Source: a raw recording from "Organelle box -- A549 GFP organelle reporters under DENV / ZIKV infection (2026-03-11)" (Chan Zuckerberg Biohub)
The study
Live A549 human lung adenocarcinoma cells, each well carrying one GFP-tagged organelle marker, were imaged in 3D every 6 h on a spinning-disk confocal, in two uninfected wells, one Dengue-virus well and one Zika-virus well per marker.

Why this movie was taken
It is one uninfected control field (well B4) among 35 fields filmed with this marker, collected so that infected and uninfected cells can be compared. Nobody chose it for what it shows. Left panel: GFP-tagged RPL36, a marker for ribosomes, as a maximum projection that may not span the cells' whole depth, reduced in size and shown with gamma 0.7; the brightest parts can saturate. Right panel: label-free phase of the same field, one plane, reconstructed from brightfield. Scale 0.353 µm per pixel; no scale bar. Only 4 frames, at 0, 6, 12 and 18 h after the first frame, so cells can move, divide or detach unseen between frames. Contrast is fixed; bleaching, drift and focus are not corrected. No virus was added to this well, and no channel reports infection.

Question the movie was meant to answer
In uninfected cells, how is the RPL36 signal distributed, and do it, cell shape or cell number change over 18 h?

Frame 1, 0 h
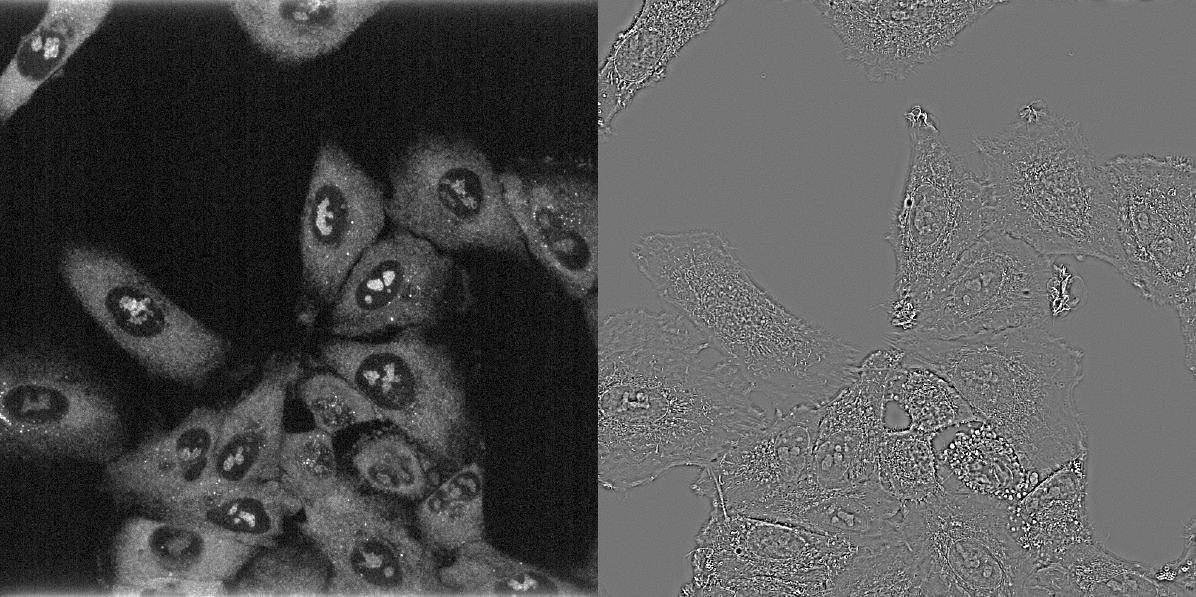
Most of these A549 lung adenocarcinoma cells are in interphase and appear to be actively supplying themselves with ribosomes. RPL36 is a large-subunit protein. From other work, it is made in the cytoplasm, imported into the nucleus and built into pre-60S particles in the nucleolus, which are then exported to translate mRNA. A GFP-tagged copy therefore marks both the assembly site and the working pool, though a still image cannot separate assembled ribosomes from free protein or measure their output.

Both pools are visible here: RPL36 fills the cytoplasm, is sparse in the nucleoplasm and concentrates in one to several nucleoli per nucleus. Some nucleoli are compact and rounded, others lobed or branched, probably reflecting differences in fusion and rRNA synthesis. Some cells also carry small cytoplasmic RPL36 puncta, perhaps lysosomal material or aggregates; the marker alone cannot say.

Two small granular neighbours in the cluster differ: their nuclei hold scattered fine RPL36 specks instead of large nucleoli, and the nucleoplasm is less sharply dark. They are probably sisters in early G1. In other cells, nucleoli reassemble from telophase into G1 through small prenucleolar bodies [PMC9576876], which these specks resemble.

About twenty cells cover some 40% of the field, most in a loose island beside open substrate. Most are flat and spread, and none shows clear mitotic rounding. One compact, highly granular cell with weaker nucleolar contrast may be stressed or simply less spread. Without virus, the next 18 h test how much ribosome distribution, shape and number vary through growth, migration and culture alone.

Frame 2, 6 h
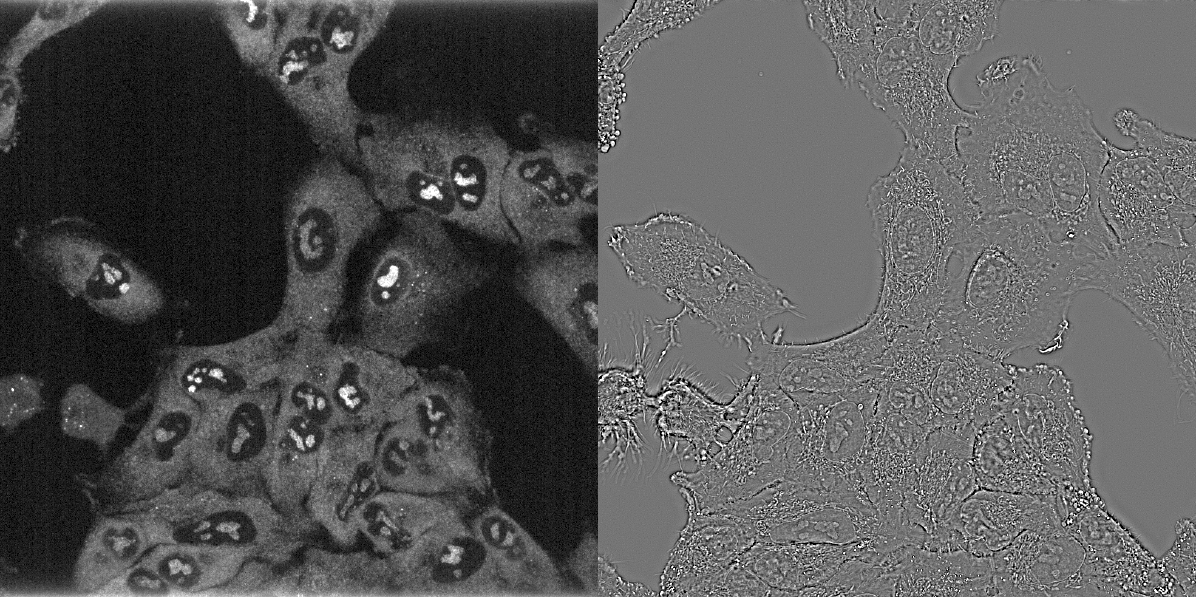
The population grows and knits together while ribosome distribution stays essentially the same. Visible nuclei rise from about twenty to nearly thirty. A549 cells divide about every 21 h [PMC4964947], so division alone would give about 24; migration into the field, where several new nuclei lie near its top and right edges, probably adds to it. Cells from above now touch the island, and its smooth concave free edge suggests tension across joined cells.

At the left margin, where one spread cell with coarse RPL36 puncta sat, two small cells anchored by spiky retraction fibres are apparently joined by a narrow bridge. They carry similar puncta in diffuse RPL36, without a clear nuclear shadow or nucleoli. They are probably fresh daughters, since nucleoli disassemble in mitosis and re-form in early G1, but division itself went unseen. Where the speckled pair lay at 0 h, two adjacent nuclei now have solid nucleoli, as expected if those sisters have rebuilt them.

At the upper right, two nuclei with bright nucleoli lie side by side without a visible boundary where one cell had a single, dimmer nucleus. This could be mitosis without completed cytokinesis, two daughters still close together, or replacement.

RPL36 still marks nucleoli and cytoplasm. In one punctate cell, several nucleoli have probably fused into a bright bean-shaped body plus a small one. Its neighbour's nucleolus dims as the nucleus enlarges from about 220 to 290 µm², perhaps through cell-cycle progress toward G2, lower assembly or a focus shift.

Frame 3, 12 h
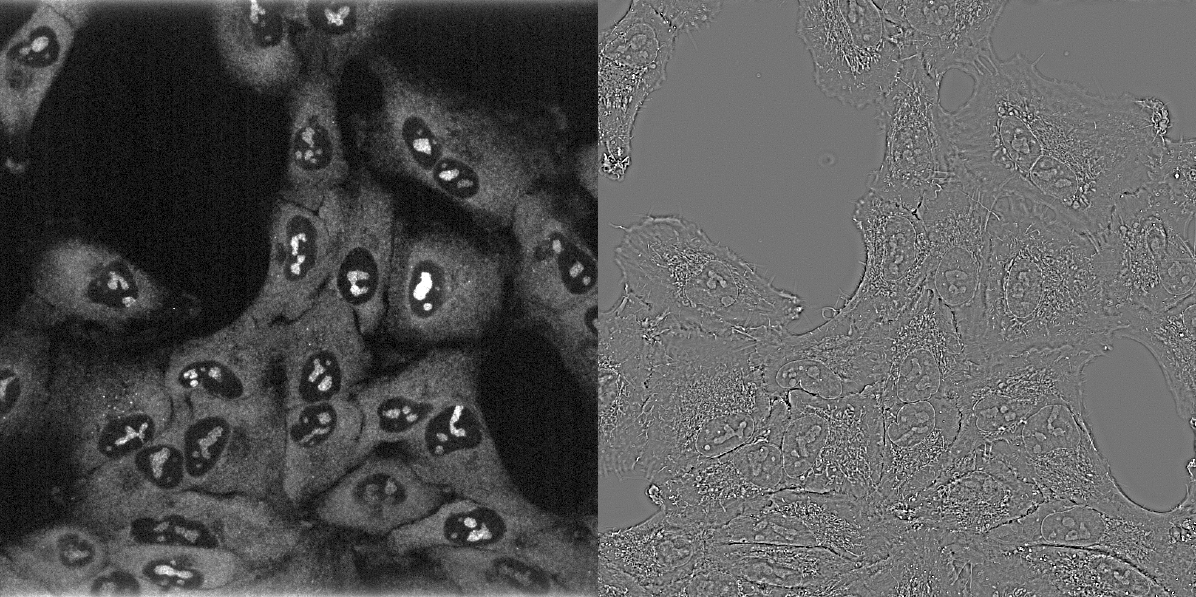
The cells mainly spread and rearrange, while ribosome distribution holds steady: RPL36 still fills the cytoplasm, is sparse in the nucleoplasm and concentrates in nucleoli. Visible nuclei stay close to thirty, so the earlier rise has not continued; division may be offset by cells leaving the field.

At the left margin, flat cells with clear nuclei and nucleoli replace the two small spiky cells, and one carries a cluster of puncta as they did. This supports the idea that they were daughters re-forming nucleoli and respreading in G1, although identity is not certain across 6 h.

Where the large cell with the dim, curved nucleolus stood, two cells now have brighter, lobed nucleoli in smaller nuclei, about 220 to 230 µm² each against nearly 290 µm² before. They are probably its daughters, making a premitotic state another explanation for the earlier dimness and enlargement, but a neighbour could have moved in. A cell from above probably migrated down beside them.

The bright two-body nucleolus persists as its cell spreads, so that layout is stable. The paired nuclei at the upper right have shifted together without a visible boundary, suggesting a binucleate cell. Beside the right-hand gap, two nuclei of unequal size also share what looks like one cell, a second possible case.

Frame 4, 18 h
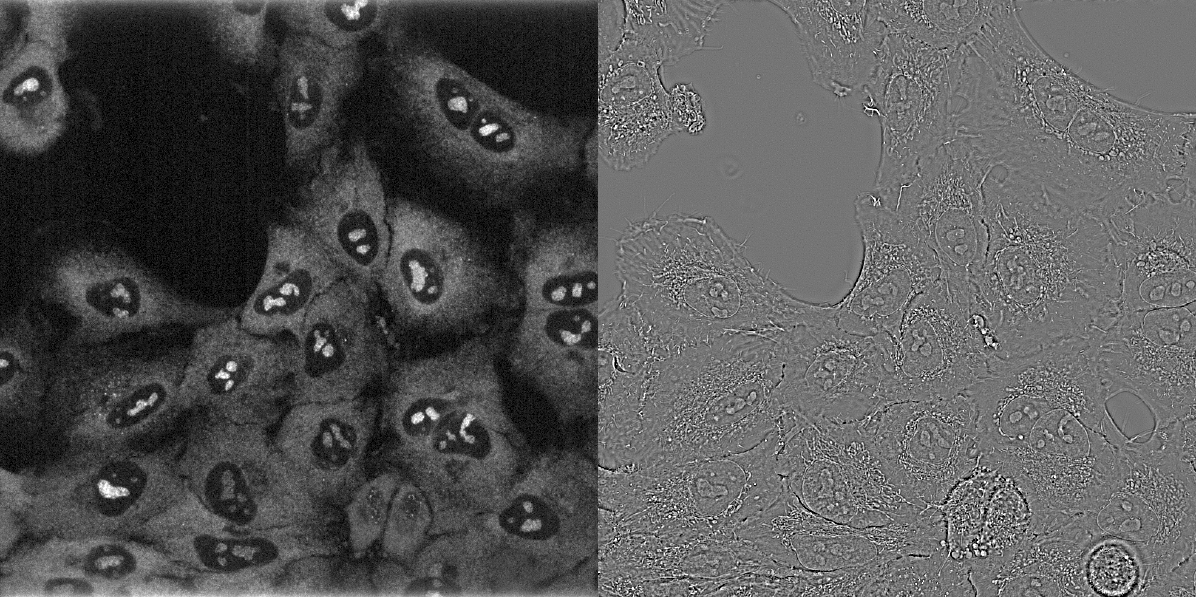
The cells keep cycling and rearranging while interphase ribosome distribution holds: RPL36 still fills the cytoplasm, avoids nucleoplasm and concentrates in nucleoli. Near the lower edge, two rounded, granular cells pressed together have RPL36 through the cytoplasm and small, only slightly darker nuclei dotted with fine specks, much like the pair at 0 h. They are probably fresh daughters beginning to rebuild nucleoli, although division again went unseen. They lie where a cell with a dim nucleolus stood at 12 h. Dimness alone does not predict division, however: two neighbours at the lower left with dim nucleoli at 6 and 12 h remain flat with single nuclei. A nearby spherical cell, about 18 µm across, could be mitotic or detaching; no distinct RPL36 signal is seen there, perhaps because it sits above the imaged depth.

The paired nuclei at the upper right travel together within one cell, supporting binucleation. The unequal pair beside the right-hand gap now overlaps without a visible boundary, making a second binucleate cell likely. The bright two-body nucleolus keeps its layout but dims, so its brightness was less stable than its shape, perhaps through lower assembly or a focus change.

Spreading neighbours nearly close the gap at the right, and cells now cover about 55% of the field. Visible nuclei remain close to thirty, so over 18 h number and shape vary more than RPL36 distribution.

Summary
These A549 cells keep a steady ribosome distribution while growing, migrating and probably dividing. From other work, RPL36 is imported into nuclei, built into pre-60S particles in nucleoli and exported as subunits for translation. Accordingly, in interphase cells it marks nucleoli and cytoplasm and is sparse in the nucleoplasm in all four frames.

At 0 h, about twenty cells form a loose island, including a small pair with fine nuclear specks, probably early-G1 sisters. By 6 h, nearly thirty nuclei are visible, probably through immigration plus division; neighbours join across open substrate, and solid nucleoli occupy the speckled pair's site. Two small cells at the left margin, apparently bridged and anchored by retraction fibres, lack clear nucleoli; flat cells with nucleoli occupy that region at 12 h, as expected if daughters rebuild nucleoli and respread. By 18 h, the right-hand gap is almost closed, and a rounded pair near the lower edge has speckled nuclei, again suggesting fresh daughters. No division was caught directly. Nucleolar shape and brightness vary between cells and over time without altering the overall pattern.

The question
RPL36 is concentrated in nucleoli, spread through the cytoplasm and low in nucleoplasm. This pattern holds in interphase cells at 0, 6, 12 and 18 h; the main exceptions are the probable daughters at 0, 6 and 18 h. Nucleolar brightness and cytoplasmic puncta do change. Cell shape changes through spreading, elongation and rounding, and covered area rises from about 40 to 55% of the field. Visible nuclei rise from about twenty to nearly thirty by 6 h, then stay near that number.

The movie answers distribution and visible change clearly, but the causes only partly: six-hour gaps and open field edges hide division, death and migration. Focus and bleaching limit brightness comparisons, and one field cannot represent all uninfected wells.

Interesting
1. Dim nucleoli sometimes precede division, but do not predict it. Cells with relatively dim nucleoli stood where probable daughters later appeared: left margin (0 to 6 h), centre (6 to 12 h, after the nucleus enlarged) and lower edge (12 to 18 h). Two equally undramatic lower-left cells with dim nucleoli stayed undivided from 6 to 18 h. Reduced assembly, cell-cycle stage or focus could explain dimness. Confidence in a link is low. Test with minute-scale 3D imaging, a FUCCI cell-cycle reporter and nascent-rRNA labelling.

2. Two cells are probably binucleate. At the upper right, one nucleus is visible near the site at 0 h and two remain paired at 6, 12 and 18 h; beside the right-hand gap, an unequal pair shares one cell at 12 and 18 h. Failed cytokinesis is possible, as is fusion or replacement. Another uninfected well also holds a large cell with paired nuclei, so virus is not needed. Binucleation is fairly likely, its origin uncertain. Test with a membrane marker, DNA stain and faster imaging.

3. Cytoplasmic RPL36 puncta thin out from 0 to 18 h: their density falls by more than half here and in two other uninfected fields, one in each uninfected well. In those two fields the total barely changes, so dilution over a growing cell area explains much of it; here the total also falls by about 40%. Clearance, bleaching, focus or cell turnover could add to this. Confidence in the cause is low. Test with LAMP1 co-labelling, autophagy inhibition and untagged autofluorescence controls.

